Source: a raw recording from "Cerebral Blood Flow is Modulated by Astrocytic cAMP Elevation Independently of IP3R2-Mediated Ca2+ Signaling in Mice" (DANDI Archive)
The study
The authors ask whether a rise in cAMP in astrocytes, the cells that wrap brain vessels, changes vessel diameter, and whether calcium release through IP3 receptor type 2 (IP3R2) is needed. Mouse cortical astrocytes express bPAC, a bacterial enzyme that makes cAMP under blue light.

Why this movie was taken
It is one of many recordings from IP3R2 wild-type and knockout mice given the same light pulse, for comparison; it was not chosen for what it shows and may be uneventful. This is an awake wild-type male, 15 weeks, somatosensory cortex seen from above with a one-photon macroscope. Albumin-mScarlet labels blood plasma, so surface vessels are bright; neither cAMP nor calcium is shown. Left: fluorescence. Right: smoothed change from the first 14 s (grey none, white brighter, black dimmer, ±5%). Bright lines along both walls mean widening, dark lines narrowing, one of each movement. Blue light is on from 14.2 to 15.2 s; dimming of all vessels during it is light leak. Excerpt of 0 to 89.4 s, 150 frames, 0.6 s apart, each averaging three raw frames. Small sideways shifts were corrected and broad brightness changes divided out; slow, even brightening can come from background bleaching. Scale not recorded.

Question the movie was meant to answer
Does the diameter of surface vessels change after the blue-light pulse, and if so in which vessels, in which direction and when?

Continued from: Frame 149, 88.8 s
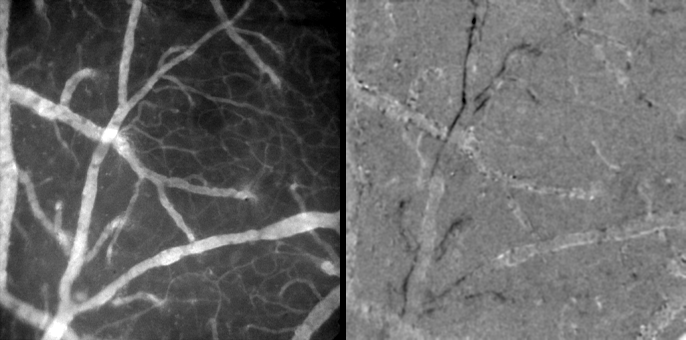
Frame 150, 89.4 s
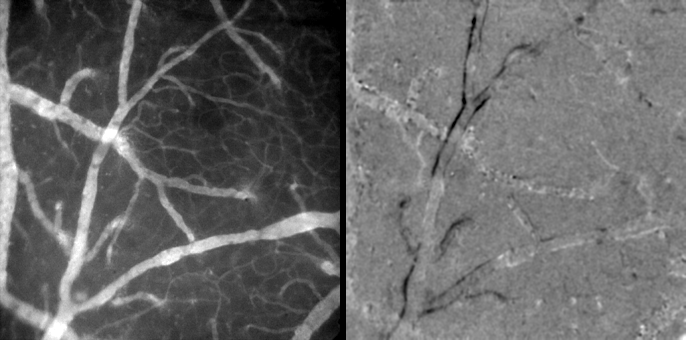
The arterial tree keeps constricting, and the narrowing deepens in the larger branches as the excerpt ends, 74 s after light-off. The side branches stay narrow, including the one that probably dives. The fork, the trunk near the vein crossing, the trunk's base and the inner long branch now carry stronger dark walls, with losses of 5 to 9%. The line is heavier along one trunk wall, and walls of the middle long branch change in opposite directions, so some of this is sideways shift.

Deepening over two samples, small branches first, fits muscle contraction spreading through the tree, or small arterioles simply reacting sooner. Mid-trunk again escapes, staying at its baseline width beside the narrowed stretch, as it kept extra width at 49.2 and 79.2 s, supporting a fixed local wall or muscle difference. The presumed oblique vein does not constrict.

Overall, the arteries swing both ways before and after the light while the large presumed veins stay steady. The tree averaged a few percent wider for about half a minute after the pulse, but later swings were as large in both directions. Nothing can be assigned to cAMP here, and without a no-light control a small effect remains possible.

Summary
The forked pial tree, presumed arterial from its behaviour, feeds this cortex; smooth muscle tone and blood pressure set its width, while the presumed veins move little. Astrocytes making cAMP could signal to that muscle, but neither cAMP nor calcium is shown.

The tree was already changing before the light: narrow at 0 and 11.4 s, wide at 7.8 and 10.2 s. It was widening again at 13.8 s, just before light onset. Strong dilations followed at 15.6, 22.2, 31.2, 35.4, 38.4, 45.0, 48.0, 57.6 and 75.0 to 76.8 s. Between them it returned to rest or constricted, notably at 29.4, 51.0 to 54.6, 64.8, 67.2, 69.0, 81.6 and 89.4 s.

Most swings recur every 2 to 3 s. In other work pial arteries oscillate at 0.1 to 1 Hz [PMC9941497] and arteriole muscle can start contracting within 0.3 s [PMC9481242], so fast changes of muscle tone are likely. Heartbeat should largely average out within 0.6 s frames. Slower shifts lie beneath, probably from arousal, movement or vasomotion. The presumed veins never clearly followed.

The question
The movie answers partly. Vessel diameter does change after the pulse, almost only in the presumed arterial tree and in both directions. Widening reaches 5 to 14% at 15.6 s, up to 15% at 22.2 and 38.4 s and 19% at 76.2 s; narrowing reaches 8 to 20% outside mid-trunk at 52.8 s. The large presumed veins stay within about 2%; one thin tributary rose about 3% from 20 to 33 s, too little to separate from its brightening.

Averaged over the swings, the tree was about 2 to 5% wider from 15 to 48 s, with the arms back at rest from 24 to 30 s, then about 5% narrower in the arms and upper trunk from 49 to 56 s. Whether light caused any of this is unanswered. The first swing began before the light, later shifts were as large, the baseline is only 14 s, and there is no no-light control. Another recording of this animal also shows large slow dilations, peaking near 29 and 86 s, and an IP3R2 knockout recording widened within seconds of its pulse. A small response remains possible.

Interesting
Mid-trunk, just below the vein crossing, follows slow dilations (12% at 76.8 s) but hardly the fast swings, which are less than half as large as just above it and later. It differed before the light too. Its muscle may be sparser or slower, or its wall stiffer. Fairly sure of the pattern, unsure of the cause; test by smooth muscle staining and local vasoconstrictor.

Side branches lead the trunk and arms by about 0.1 to 0.2 s and mid-trunk by about 0.35 s. Small arterioles may react faster, or dilation may spread from them. Moderate confidence, as the lead is shorter than a frame; test with fast diameter line scans in several branches.

Swings recur about every 2.4 s before and after the light. Fast vasomotion is likely, but breathing, or heartbeat if exposures were very brief, could contribute. Moderate confidence; test with faster imaging alongside ECG, breathing, pupil and movement recordings, and smooth muscle calcium.

